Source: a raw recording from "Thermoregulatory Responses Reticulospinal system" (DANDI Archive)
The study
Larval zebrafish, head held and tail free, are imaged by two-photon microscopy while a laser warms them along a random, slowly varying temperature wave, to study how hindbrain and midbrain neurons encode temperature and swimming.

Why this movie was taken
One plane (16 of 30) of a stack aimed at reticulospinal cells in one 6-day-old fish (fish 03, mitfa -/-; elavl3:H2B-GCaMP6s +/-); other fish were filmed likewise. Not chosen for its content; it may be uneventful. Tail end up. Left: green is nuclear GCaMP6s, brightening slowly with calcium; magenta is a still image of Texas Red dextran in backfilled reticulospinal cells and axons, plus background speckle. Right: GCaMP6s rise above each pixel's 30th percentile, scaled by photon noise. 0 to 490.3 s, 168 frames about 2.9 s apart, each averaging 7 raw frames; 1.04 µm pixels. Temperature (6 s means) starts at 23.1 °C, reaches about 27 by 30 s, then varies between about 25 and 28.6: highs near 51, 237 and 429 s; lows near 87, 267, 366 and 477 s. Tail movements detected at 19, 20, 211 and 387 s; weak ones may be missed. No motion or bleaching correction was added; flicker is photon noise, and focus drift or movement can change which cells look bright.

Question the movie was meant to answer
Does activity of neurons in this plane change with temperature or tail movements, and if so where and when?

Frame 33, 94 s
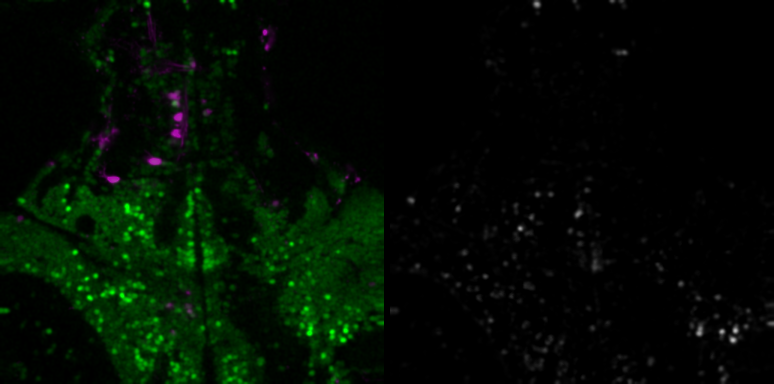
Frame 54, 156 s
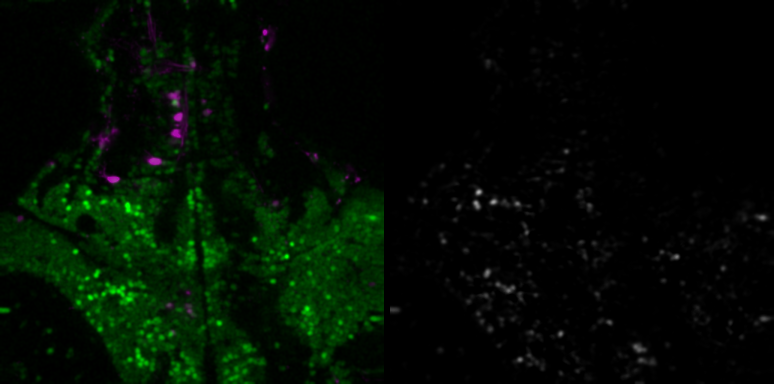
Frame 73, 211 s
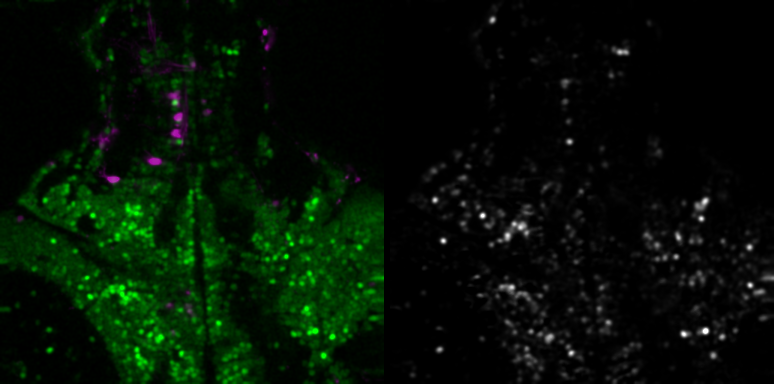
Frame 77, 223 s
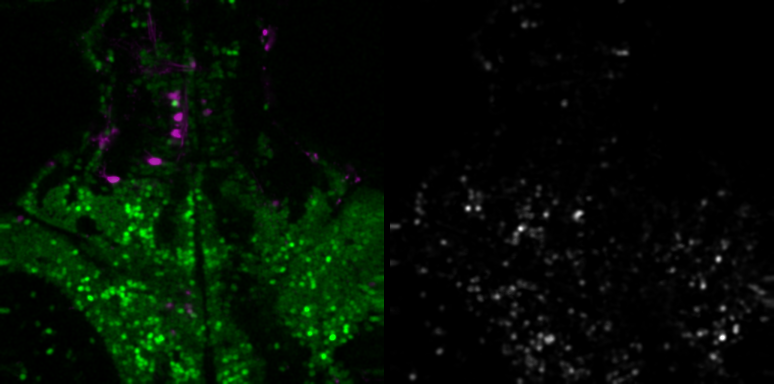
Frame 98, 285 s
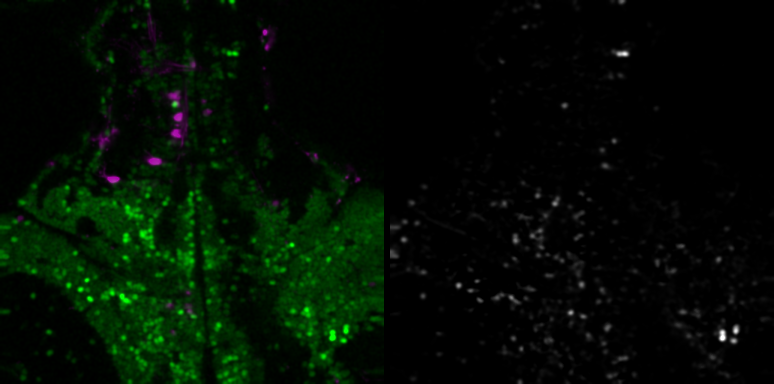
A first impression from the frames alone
A neuron that rises with each cooling phase and fades when cooling stops. This nucleus brightens near 88, 176, 264, 358, 450 and 476 s, each time as temperature falls. It is dim or absent on warm plateaus and in the post-swim frames. It fades by about 376 s while the water is still near 25.2 °C, and dims around 464 s when the fall pauses. That fits a rate-of-cooling (OFF-type) signal better than a cold-level signal. The compact group beside it stays in place and steady. Six repeats in one recording are unusual for an untargeted plane. Against it, many nuclei in the plane also change with the rate of temperature change, so a thermally driven focus shift could bring this nucleus in and out.

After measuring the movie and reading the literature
Brain cells that fire when water gets cooler
In a young zebrafish whose water was slowly warmed and cooled, one brain cell and a close neighbour lit up in about half of the cooling episodes, mostly the larger ones, and faded afterwards; the source laboratory has already described cells that respond to falling temperature.

What could not be tested comes first: there was no z-stack, neighbouring plane, inert nuclear marker or cooling step. So a change of depth is argued against here, not excluded, and the cause of the signal is untested.

Larval zebrafish must notice water becoming cooler as well as warmer. The first reader picked one nucleus that seemed to brighten whenever the water cooled. It is there. After registration it rises about four- to six-fold at all six stated times and is dim at warm highs and after a swim. Peaks touch the display ceiling, so heights are not reliable.

It does not answer every cooling phase: five of nine are strong, two moderate, two almost absent, including the steepest. It also has company. A neighbour behaves alike, and a close pair does so less convincingly: three of 11 usable spots nearby.

What does it encode? Absolute cold fits worst. Temperature relative to its recent average fits better than cooling rate, within the data and on unseen halves. But a slow rate signal is a near relative, and on one half their correlations were almost tied. An adapting OFF response is my preferred reading, at about 60%.

The serious rival is optical. Heating expands the preparation and the tissue shifts about five pixels. Displacement alone follows part of every trace, and the neighbour's in-sample fit is better with displacement than with either simple thermal model. Yet the main nucleus is often off at the same position, nuclei between the responders do not brighten, and its link to cooling survives removal of displacement and surrounding structure, as does the neighbour's. The close pair's barely does, so I claim only two cells. Frame averaging and smoothing blur timing to about three seconds but cannot create six rises over tens of seconds in one nucleus; the baseline-subtracted panel was not used.

It is the best match among 477 spots, and no shifted stimulus comes close. The same regressor finds 25 spots in the five other fish, clearly in three and weakly in two, with almost none for mismatched temperatures. Whether they are the same cell type is unknown.

The source is the eLife 2023 MINE paper, PMC10310322, whose data statement lists this dandiset. It already describes clusters driven by falling temperature and by cold, and cites earlier rate-of-change neurons. The backfill fish were a control and not registered to the atlas. This is a clean example of a known class, with little left as new.

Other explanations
1. Thermal focus or position shift. Real here: tissue moves about 5 px in y, correlating 0.56 with temperature. Evidence for it: quadratic displacement gives in-sample R2 0.40 for A and 0.55 for B (above B's 0.47 level and 0.45 rate); across halves its r is 0.56-0.70 for all three spots, and for A its R2 on one half (0.38) beats rate. ON frames resemble each other (0.877) more than they resemble y-matched OFF frames (0.861). Against it: y-matched ON and OFF frames are as alike as OFF frames among themselves (0.861 v 0.867); A is off in 30 of 84 frames within the ON y range; displacement plus surround does not predict the other half (R2 -0.86, -3.5 for A), though a 6-component fit of that kind may simply overfit; partial correlations remain; intervening nuclei do not brighten. The record lists z stabilisation. About 8% as the whole cause for A, 12% for B, 45% for C/D, whose partial correlation is 0.34 against a null maximum of 0.29.
2. Slow cooling-rate cell. The reader's idea; 25-30%. Against: steepest episode gave almost nothing.
3. Cold-level cell. Worst fit for A, which fades near 25.2 °C; about 8%. More open for B, which was brightest (145) at the cold start.
4. Swim-related. None of six peaks is at a detected swim (19, 20, 211, 387 s); weak swims may be missed. Below 5%.
5. Chance among 353 usable spots. No circular shift reaches A's r. Below 2%.

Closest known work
PMC10310322 (opened; parts read) is the nearest: same data and stimulus; reports neurons for slow temperature decrease (cluster 4), cold level (cluster 12), adapting and derivative responses. Differs: cluster 4 is forebrain-enriched, and this pair is not singled out. What is left as new: only an example of the class beside the labelled reticulospinal cells. It cites Haesemeyer et al. 2018 for rate-of-change neurons and Haesemeyer et al. 2019 for integration of temperature fluctuations; neither was found in the searchable set or opened. From memory, unverified: the 2018 work described hindbrain OFF cells, which would remove even that. PMC4843090 (abstract only, not opened): cooling-excited thermoreceptors in cockroach antennae; different animal and stage.

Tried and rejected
My first draft said the cells ignore brief steep dips; withdrawn, because the similar 167-179 s episode (1.03 °C, 0.087 °C/s) gave a strong response in A (111). "One-sided" also withdrawn: no true mirror test was possible. Unregistered correlation maps showed edge stripes from movement and were not used. The first registration call failed. Simple level and pure rate were rejected as best description, and a level-times-rate product gave A no gain (0.58 v 0.58). Surround components gave unstable predictions. Searches found nothing closer.

